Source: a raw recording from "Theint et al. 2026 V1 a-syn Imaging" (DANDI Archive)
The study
Lewy body dementias involve alpha-synuclein aggregates in cortical neurons and impaired visual perception. The authors inject primary visual cortex (V1) of Thy1-jRGECO1a mice with alpha-synuclein pre-formed fibrils, which seed aggregates, or a control solution, then image awake mice through a cranial window over the following months.

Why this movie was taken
It is one of many recordings made to compare spontaneous and visually evoked activity. This one is spontaneous, in front of a black screen, 3 months after injection; the file does not say which injection was given. The mouse is awake and head-fixed; upper layers of V1 are filmed by two-photon microscopy. Left: jRGECO1a fluorescence, brighter when neurons and their processes fire; it does not report aggregates. Right: the same field as dF/F against each pixel's 30th percentile, 0% black to 76% white; faint flickering grain is photon noise. The clip is a 59.6 s excerpt (raw frames 711-1310 of 3000, at 10 Hz), 4 averaged per frame, so 0.4 s per frame and brief events are blurred. Pixels are 1.1 µm. Frames were rigidly aligned (largest shift 12 raw pixels); motion in depth remains and bleaching is uncorrected. The view may be rotated or mirrored.

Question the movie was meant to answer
Which neurons are active without a visual stimulus, when and how strongly?

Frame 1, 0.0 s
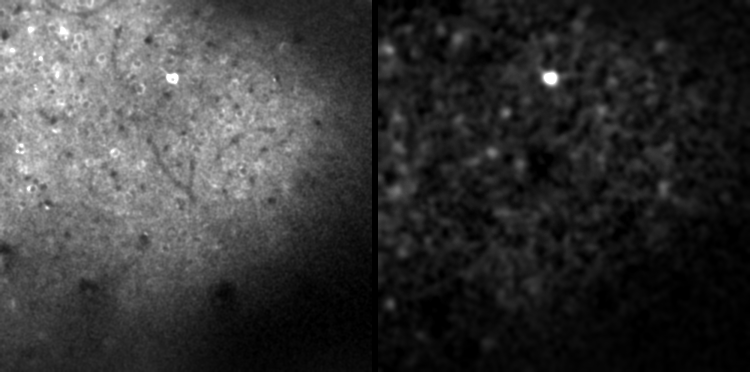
Pyramidal neurons in the upper layers of V1 carry the calcium sensor jRGECO1a. Each action potential opens voltage-gated calcium channels, calcium binds the sensor, and fluorescence rises within tens of milliseconds, then fades as calcium is pumped out and the sensor releases it. In V1 of other Thy1-jRGECO1a mice the half-decay is only about 0.11-0.18 s (PMC6181368), so a single burst should mostly clear within one or two frames. Many cell bodies appear as rings because the sensor fills the cytoplasm and is largely kept out of the nucleus. Between them lies neuropil, the mesh of dendrites and axons whose summed signal makes the haze, while unlabelled blood vessels cross it as dark, branching lines.

With only a black screen ahead, activity should come mostly from recurrent cortical input, with a contribution from arousal and movement that may be modest: in darkness, most V1 excitatory neurons barely responded to running in another study (PMC5030095). The recording asks which cells fire under these conditions. In the wider study, this bears on whether seeded alpha-synuclein alters cortical excitability, but this mouse's injection is unknown.

At this moment few cell bodies are strongly active, although the neuropil sits several percent above its own baseline. One neuron stands far above the rest, at or beyond the 76% display limit, probably from a burst of spikes. Several cells bright in raw fluorescence show little dF/F, so their brightness reflects high sensor content, sensor trapped in lysosomes (known for these mice, PMC6181368) or sustained calcium rather than a fresh transient.

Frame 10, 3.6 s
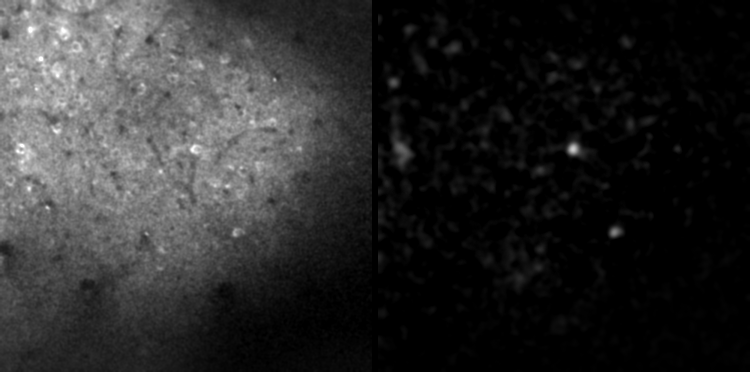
Firing passes among scattered neurons, then several become active almost together. The neuron that dominated at the start is still at the display limit at 0.4 s, about two-thirds of that at 0.8 s and near baseline by 1.2 s. With a sensor that clears this quickly, it probably kept spiking for the first half second or more. It is barely visible afterward, so its earlier brightness was mostly calcium. Weaker cells at the left edge and lower left join it at 0.4 s. Single cells near the forked vessel follow, one of them raised continuously from 1.6 to 2.4 s. By 2.8 s a neuron above the centre is strong, and at 3.2 s it, a central neuron and cells at the left edge brighten together, with weaker signals elsewhere. The left-edge cells were already bright in raw fluorescence, so they respond above a high resting signal.

By 3.6 s the central neuron and one below it stand out while most others have faded. Shared recurrent or arousal-related input could cause such coincidence, but one episode cannot show that. The field-wide drop in dF/F suggests quieter neuropil or a small shift in depth, which could also explain some of the abrupt fading.

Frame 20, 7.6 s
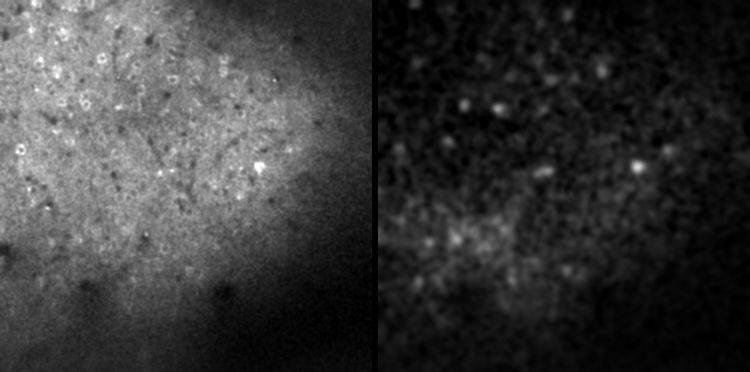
Active firing passes from one small set of neurons to another, separated by a lull. The central neuron dips at 4.0 s, recovers and is again near the display limit at 4.8 s. Its signal spans 2.8-5.2 s with peaks at 3.2 and 4.8 s, which means at least two bursts rather than one slowly clearing transient. By 5.6 s it has gone dark and almost no cell stands out.

At 6.4 s a different neuron, toward the left and already rising at 6.0 s, reaches the display limit while weaker cells near the forked vessel rise. It is still at the limit at 6.8 s, strong at 7.2 s and down to about a third by 7.6 s, so it also kept spiking for a second or so. A neuron on the right and several dimmer ones then take over. A diffuse patch at lower left also brightens, probably local dendrites and axons receiving or carrying shared input.

The set of visible cell rings drifts slowly across this interval while the forked vessel keeps much the same contrast, so focal depth probably moved gradually. That could shade slow changes but not the abrupt onsets.

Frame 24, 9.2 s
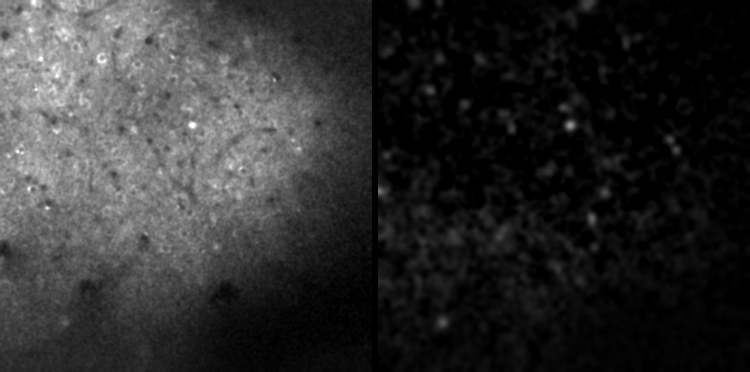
A brief, partly synchronous episode peaks and then dies away. At 8.0 s, a neuron above and left of centre, one near the left edge and one in the lower-left patch all brighten strongly, with weaker cells joining them. The lower-left tissue as a whole rises about 21%, against about 6% at upper left, and several cells stand out within its haze. This favours real local activity there, with cell bodies and neuropil rising together, perhaps through shared recurrent or arousal-related input.

Decay differs between cells. The right-hand neuron is strong through 8.0 s but largely gone by 8.4 s, as expected of a fast sensor once spiking stops, while the lower-left cell fades over three frames, so it probably went on spiking. Two adjoining spots by the forked vessel stay moderately raised from 7.6 to 8.8 s. They are smaller than cell bodies, so they may be active processes or small structures passing through focus.

By 9.2 s most cells are quiet, though lower-left neuropil is still several percent up. One compact central spot, dim at 8.4 s, is very bright in raw fluorescence at 8.8-9.2 s, so it shows either a brief transient or a small object moving into focus.

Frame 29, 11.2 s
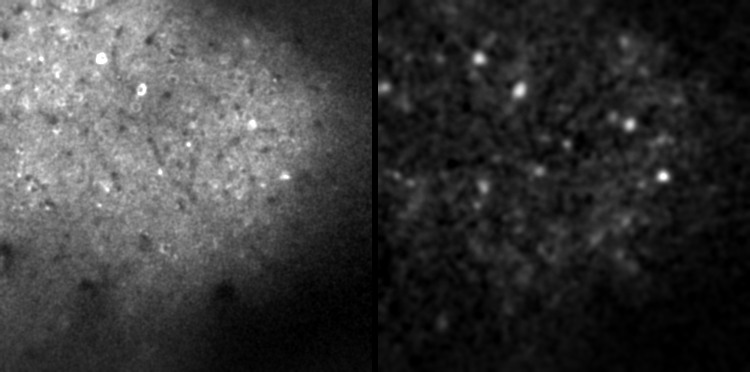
The network passes through a lull and then recruits several neurons almost together. At 9.6-10.0 s only a cell at the top edge fires strongly, fading by 10.4 s while neuropil elsewhere stays near baseline. The compact central spot of 9.2 s is gone by 9.6 s. An upper-right neuron is then active at 10.4-10.8 s. At 10.8 s a ring-shaped neuron above and left of centre jumps sharply and is stronger still at 11.2 s, when an upper-left cell and two on the right join it. The rightmost was weakly raised at 10.4 s, so recruitment is staggered.

Neuropil rises by about 10% within one frame at 11.2 s across much of the field, suggesting widespread shared input, perhaps arousal-related. The pattern of visible rings also changes more than usual then, so a depth shift may contribute. However, the ring-shaped neuron fired before that change, and the upper-left cell was already in view as a ring, favouring real calcium rises.

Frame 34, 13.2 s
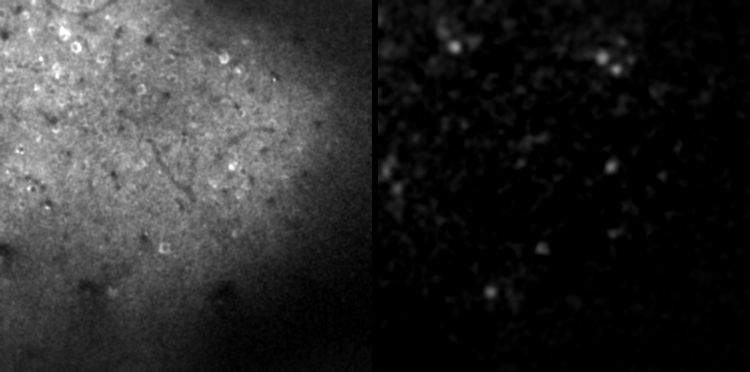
The shared episode breaks into a staggered sequence of firing, then gives way to a field-wide lull. The ring-shaped neuron drops sharply by 11.6 s, while the upper-left cell fades more slowly. The rightmost neuron stays strong to 12.4 s and is nearly gone by 13.2 s. A plateau of over a second suggests repeated spiking, and its persistence while the vessel's sharpness varied argues against focus alone.

Others join as it continues: a left-hand cell and one on the lower right at 12.0 s, then the latter's close neighbour, which holds at the display limit from 12.4 to 12.8 s. A cluster of lower cells rises only at 12.4 s, a brief local co-activation or a passing focal change.

By 13.2 s neuropil is near baseline and only a few cells are moderately raised, including a pair at upper right. Shared input has probably waned, but the forked vessel is now sharp, so a depth shift may deepen the apparent silence.

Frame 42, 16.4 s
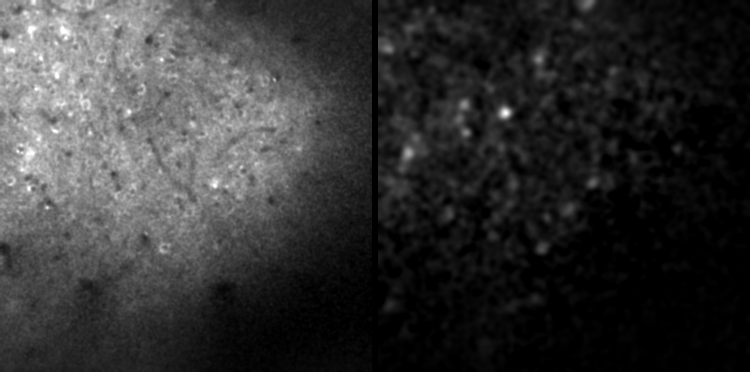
The lull gives way to single-neuron firing, then to a broader recruitment. At 13.6 s the network is nearly silent, with one lower ring-shaped neuron moderately raised. By 14.4 s a neuron below and left of the forked vessel fires strongly, peaks at 14.8 s, fades by 15.2 s and is gone by 16.0 s. It rises with little wider neuropil signal, so its drive was probably local. The lower ring cell dips at 14.8 s and rebounds at 15.2 s, which suggests separate bursts, though axial motion could contribute.

At 16.0 s two neurons above and left of centre brighten strongly, with weaker cells around them and on the right. A faint line leading from the left one may be an active dendrite. By 16.4 s that cell has largely faded while its partner stays bright, probably through longer firing. Neuropil now rises over much of the field while the vessel remains visible, favouring a real, shared input over focus alone.

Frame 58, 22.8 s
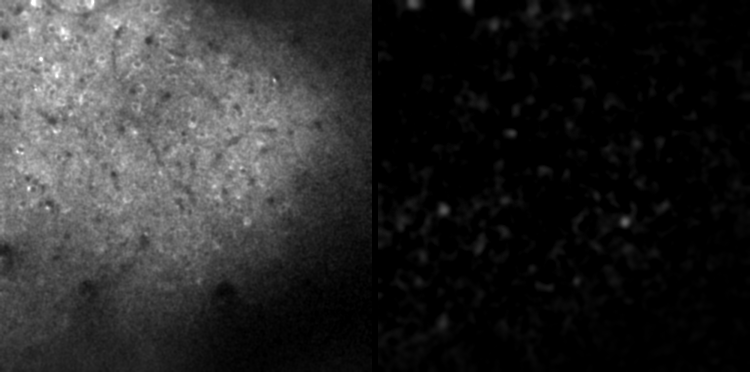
The network stays active for several seconds, is recruited broadly at 18.8 s, and then falls into a deep lull. The neuron dominant at 16.4 s gives way by 17.6 s to scattered cells at upper left, right and beside the forked vessel, and by 18.4 s mostly others, including one at the left edge and one at the right margin, are brightest. At 18.8 s neuropil jumps by about 9% in one frame, a neuron at upper left and one at the left edge reach the display limit, and about ten more cells are raised. The pattern of visible cells changes no more than usual at that step, so this is good evidence for shared input reaching many neurons together.

A ring-shaped neuron above and left of centre is active at 17.6 s, near baseline at 18.4 s and strong again at 19.6 s; its ring stays visible throughout, which favours two separate bursts. At 20.4-21.2 s an adjoining pair fires strongly at or beside the 16.4 s neuron, one member after the other, while neuropil rises again. During this second wave the set of visible rings changes and then stays changed, so the focal plane shifted and part of the wave may be that shift.

A top-edge neuron fires alone at 22.0 s. By 22.8 s cells and neuropil are almost silent. The new plane is steady by then, so the quiet is probably real for the cells now in view, though it is not the same view as before. The lower ring cell disappears and returns in raw fluorescence too, so its earlier separate bursts may partly be focus.

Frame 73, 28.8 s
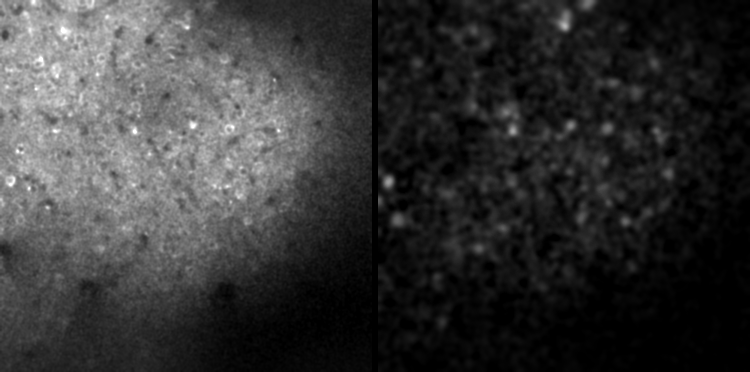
The network stays in its lull for about five seconds, with only sparse firing, and then neuropil and many neurons rise together. At 24.0 s a few separated cells are moderately raised, including one above and left of centre and a ring-shaped neuron at lower right, but by 24.8 s almost all are near baseline. The lower-right neuron rises again at 25.6 and 28.0 s, probably in separate weak bursts. A neuron to the right of the forked vessel is weakly active at 26.0-26.8 s and again from 28.0 s while the neuropil is dark, so its drive was probably local or its own. The pattern of visible cells is unusually steady through the lull, so the quiet belongs to the cells and not to a moving focus.

Recruitment comes in two steps. At 28.4 s the neuron right of the fork and two cells above and left of centre brighten as neuropil starts to lift, and by 28.8 s scattered cells at the top, centre and left edge brighten over neuropil about 9% higher than at 28.0 s, suggesting returning shared input. The forked vessel loses contrast at both steps and new rings appear, so a small depth shift accompanies the rise. Body movement could shift the brain while arousal drives the cortex, so the two explanations are not exclusive.

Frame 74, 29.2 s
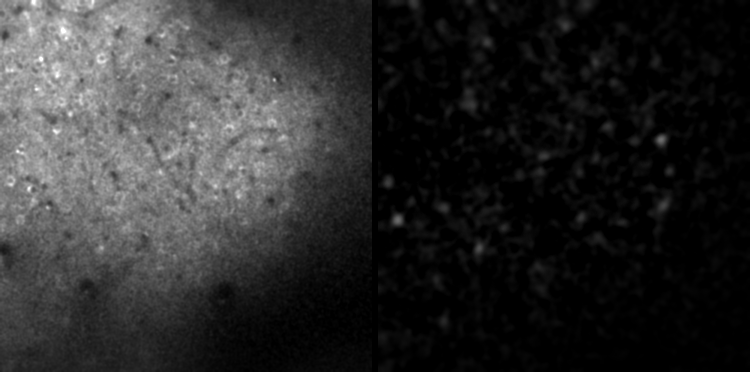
The episode of 28.8 s ends within a single 0.4 s step, leaving a near-silent network with a few moderately active neurons. Neuropil falls by about 7% across the field, and the three cells that stood out in a row through the centre lose nearly all their dF/F together. Calcium clearance alone could be this fast, because jRGECO1a in V1 neurons of Thy1 mice has a half-decay of about 0.11-0.18 s (PMC6181368); what is unusual is that so many cells stop together. The forked vessel also regains its contrast and two of those cells nearly vanish from raw fluorescence, so some probably left the focal plane, although a quiet cell with little resting signal would fade from view as well.

Not every neuron follows. The lower of the two left-edge cells stays about as bright, a lower-left cell persists more weakly, and a right-hand neuron rises, so calcium in these cells probably does reflect recent firing, though the riser may have moved into focus. The rise and fall are therefore best read as a brief shared event seen through a slightly moving focus, and neither part can be separated here.

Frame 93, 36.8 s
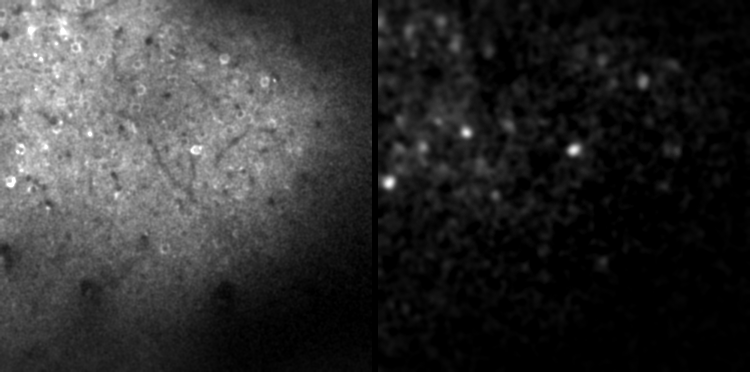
The network leaves its lull and fires strongly again, with different small groups of neurons taking turns. At 30.4 s a few lower-right cells are moderately raised. By 31.6 s well-separated neurons from the top edge to the lower right are strongly active, including one left of the forked vessel. At 32.0 s four of them, at the top edge, left and lower right, are at or near the display limit, and by 32.8 s activity has moved mainly to the right and lower cells. Neuropil is at or below its baseline from 32.0 to 33.2 s, so these bursts need little widespread input. The set of visible rings changes at about 31.2-31.6 s, just as this begins, so a shift of the focal plane may have brought some of these cells into view.

A second burst belongs to the left side: at 33.6-34.0 s a compact left-hand cell and a neuron above and left of centre reach the display limit, with a left-edge cell firing at 33.6 s, while upper-left neuropil rises. After a weak spell at 34.4 s, a lower ring-shaped cell fires at 34.8 and 35.6 s and the neuron left of the vessel at 35.2-35.6 s. The ring cell stays visible at 34.4 s while its dF/F is near baseline, which favours separate bursts over focus.

By 36.8 s both have faded. A neuron beside the fork, the upper left-edge cell and the compact left-hand cell dominate, the last two in repeat bursts, while upper-left neuropil brightens again, probably through regional input. The vessel is in clear view, so this recruitment is probably real.

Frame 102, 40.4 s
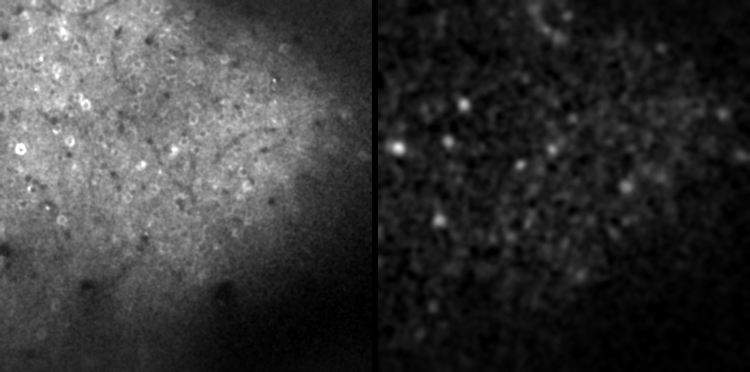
The network drops into a brief lull, then a small group on the left fires strongly and for longer than most earlier cells. The three neurons that dominated at 36.8 s are dim or near baseline by 37.6 s, when one to the right of the fork is active. Two ring-shaped neurons above and left of centre follow at 38.0 s and fall near baseline by 38.4 s. The lower one's ring stays visible and the vessel sharp, which favours spiking having stopped over a focus change. By 38.8 s almost nothing is raised.

At 39.2 s an upper-left neuron and two at the left edge brighten together, all at or near the display limit by 39.6 s. The lower of the edge pair was already in view as a ring and holds the limit to 40.0 s, so it kept spiking. The upper-left neuron loses only about a third of its signal between 39.6 and 40.4 s. That is far slower than this sensor clears, so it too must have gone on firing at a falling rate.

Neuropil climbs with the group, from its low at 38.8 s through 40.4 s, as expected if shared input spread through the network. A neuron left of the fork joins at 40.0 s and others by 40.4 s. The vessel blurs then, so this final, broader recruitment is less certain.

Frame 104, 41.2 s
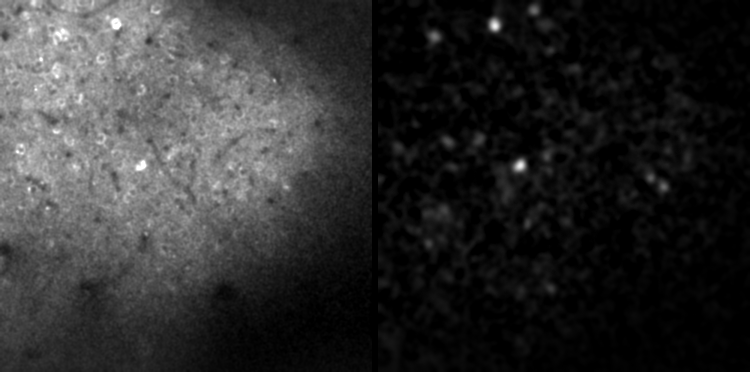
The broad recruitment of 40.4 s ends, and firing narrows to a few neurons that need little field-wide input. The neuron just left of the forked vessel, moderately raised at 40.4 s, comes close to the display limit at 40.8 s and stays strong at 41.2 s while the neuropil around it is near baseline, probably through continued spiking driven locally. A neuron near the top edge is in view as a ring and only weakly raised at 40.8 s, then jumps by 41.2 s with the vessel sharp throughout, which favours a real burst. Two upper neighbours and a right-hand pair rise more modestly then.

The lower left-edge cell drops to about a third of its signal by 40.8 s while its ring remains visible, as expected of this fast sensor once spiking stops. A cell beside the fork vanishes from raw fluorescence as the vessel sharpens, so some of the breadth at 40.4 s may owe to focus, but the overall pattern of visible cells changes little between these frames.

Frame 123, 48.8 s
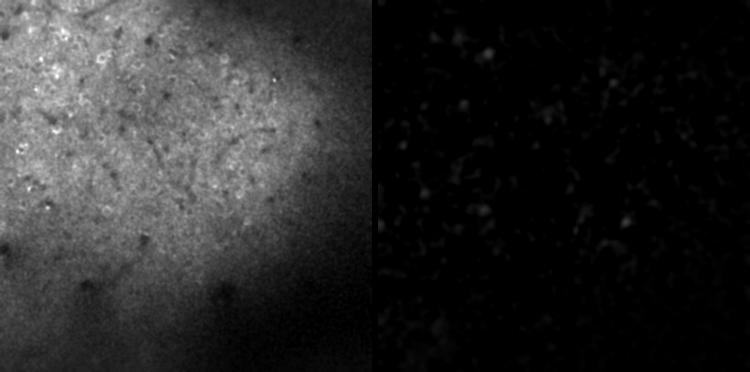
The network fires one more broad burst and then winds down into the deepest lull so far. At 41.6 s neuropil rises again and eight or so cells are raised, with the neuron left of the fork at the display limit beside a smaller neighbour, and a right-hand neuron strong. By 42.0 s the neuropil has fallen back below baseline while the neuron left of the fork fades over about a second, reaching baseline by 43.2 s, probably with a few late spikes. It is faintly raised again only at 44.8 s, a separate small event.

An upper-left neuron, already in view as a ring at 41.2 s, fires strongly at 43.6 s, is near baseline by 44.4 s and fires again, more strongly, at 45.6-46.0 s. Its ring persists between, so these are two bursts. Two lower neurons join at 46.0 s over raised lower-left neuropil. The set of visible rings changes at about 43.2 s and mostly stays changed, so the later part of this interval samples a slightly different plane.

At 47.2-47.6 s neuropil is uniformly dark, having lost about 10% within one frame, and only one compact left-hand cell is weakly raised. Rings and vessels stay unchanged through that step, and bright spots that do not follow calcium keep their brightness. A focus shift, dimmer illumination or bleaching is therefore unlikely, and neuropil calcium probably did fall. Only weak, scattered signals return by 48.8 s.

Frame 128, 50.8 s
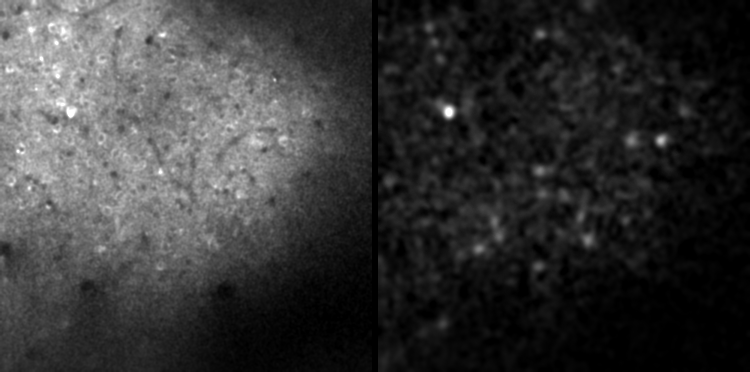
The network's output reaches its lowest point of the clip so far, then rebounds within a second into one strong burst amid broader, weaker activity. A few cells are faintly raised at 49.2 s, but by 49.6-50.0 s no neuron or neuropil rises above baseline, and the tissue glows 13-15% below its usual level. Compact bright spots, probably sensor trapped in lysosomes that no longer responds to calcium, keep their full brightness while the haze around them darkens. This argues against dimmer illumination, blood absorption, bleaching or a large depth shift, and suggests that the neuropil itself fell silent, as if its normal background of spiking and synaptic input had paused. Many rings stay visible, so the cells have not left view.

Neuropil then recovers by about 20% in two steps to 50.8 s, the largest rise of the clip so far, consistent with returning shared input. Weak scattered signals come first at 50.4 s. By 50.8 s a left-hand neuron jumps to the display limit and a pair on the right beside the curved vessel is raised, the outer one more strongly. The forked vessel stays visible, but new rings appear too, so focus may add to the recruitment. The abrupt jump of the left-hand neuron fits a spike burst.

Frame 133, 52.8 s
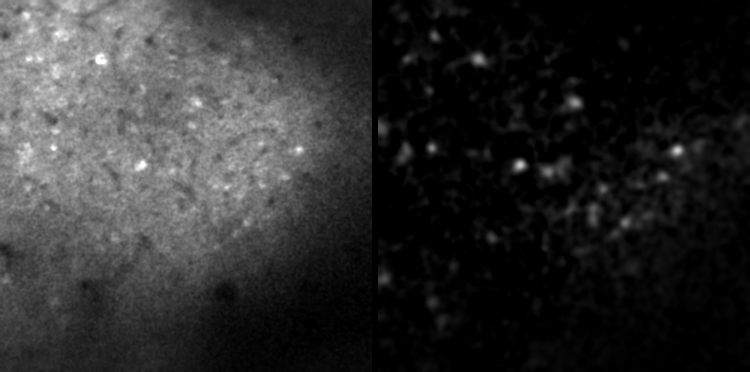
The network continues its rebound as a relay: neurons fire in turn while the broad neuropil lift of 50.8 s fades. The left-hand neuron drops from the display limit to a moderate signal by 51.2 s and is faint by 51.6 s, as expected of a short burst followed by calcium clearance. A left-edge cell is strong only at 51.2 s, then disappears from raw fluorescence too, so focus may have cut its signal short.

By 52.0 s an upper-left neuron reaches the display limit and another, left of the forked vessel, rises strongly, peaking at 52.4 s. The vessel is still visible as they rise, favouring real spiking. Both remain raised at 52.8 s, longer than this fast sensor would hold one burst, so they probably fired repeatedly.

By then a right-hand neuron has strengthened and left-side neuropil is almost dark, suggesting that shared input has waned. However, the vessel and many rings have blurred, so a depth shift probably contributes to this final change.

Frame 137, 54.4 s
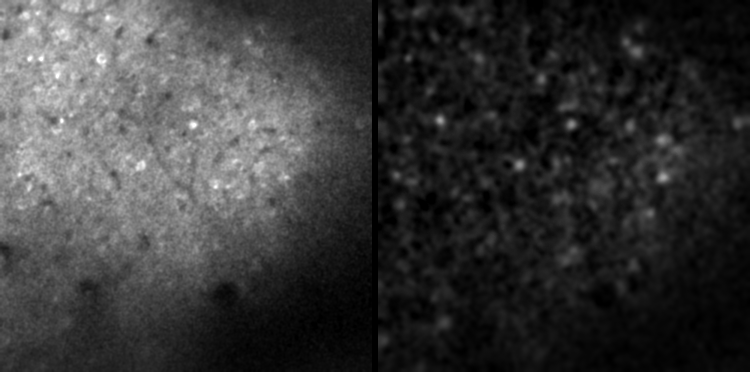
The relay continues, from one neuron above and left of centre to others on the right, but the tissue moves more here than anywhere earlier in the clip. The neuron above and left of centre is strongly active at 53.2-53.6 s, but by 54.0 s it is gone from raw fluorescence too, so focus probably cut its signal short. A faint line below it at 53.2 s follows the left branch of the forked vessel, so vessel displacement is as likely as an active dendrite. A neuron near the upper-left corner is raised at 53.6 s.

A right-hand neuron, already moderate at 53.6 s, peaks near the limit at 54.0 s and halves by 54.4 s, as expected of a short burst followed by calcium clearance. A compact central cell is bright in raw fluorescence from 54.0 s, having been dim at 53.2 s, so it either fired or came into focus. The neuron left of the fork disappears by 53.2 s and returns as a ring at 54.4 s as the vessel sharpens, so that gap mostly reflects depth.

The whole field brightens at 53.2 s, falls back by 54.0 s and brightens again at 54.4 s, nearly as much as in the clearest waves. The vessel nearly disappears at 53.2 s and the pattern of visible cells changes most sharply at 53.2 and 54.4 s, exactly when the field brightens. Shared input may be arriving as the animal moves, but here the broad rises cannot be credited to firing.

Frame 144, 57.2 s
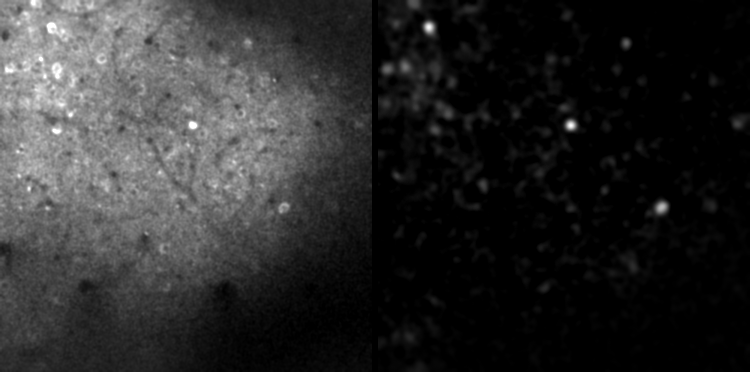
The network moves from one brief burst to a sustained overlap of three widely separated neurons, then quietens around them. The cell left of the fork reaches the display limit at 54.8 s with the vessel sharp, but is only moderate by 55.2 s as the field blurs, so focus may have hastened its fall. The tissue settles after about 55.6 s.

At 56.0 s cells at upper left and centre rise over raised neuropil, among the strongest field-wide lifts of the clip. By 56.4 s the upper-left neuron and one at lower right reach the limit, followed at 56.8 s by the compact central cell. Their overlap allows shared input, but the staggered peaks suggest cell-specific drive too. The central cell had been dim at 54.8-55.2 s and the forked vessel was in clear view as it rose, so renewed spiking is likely. By 57.2 s the lower-right cell has dimmed with its ring clear, consistent with spiking having slowed. Neuropil is back at baseline, so the three neurons outlast whatever shared input there was.

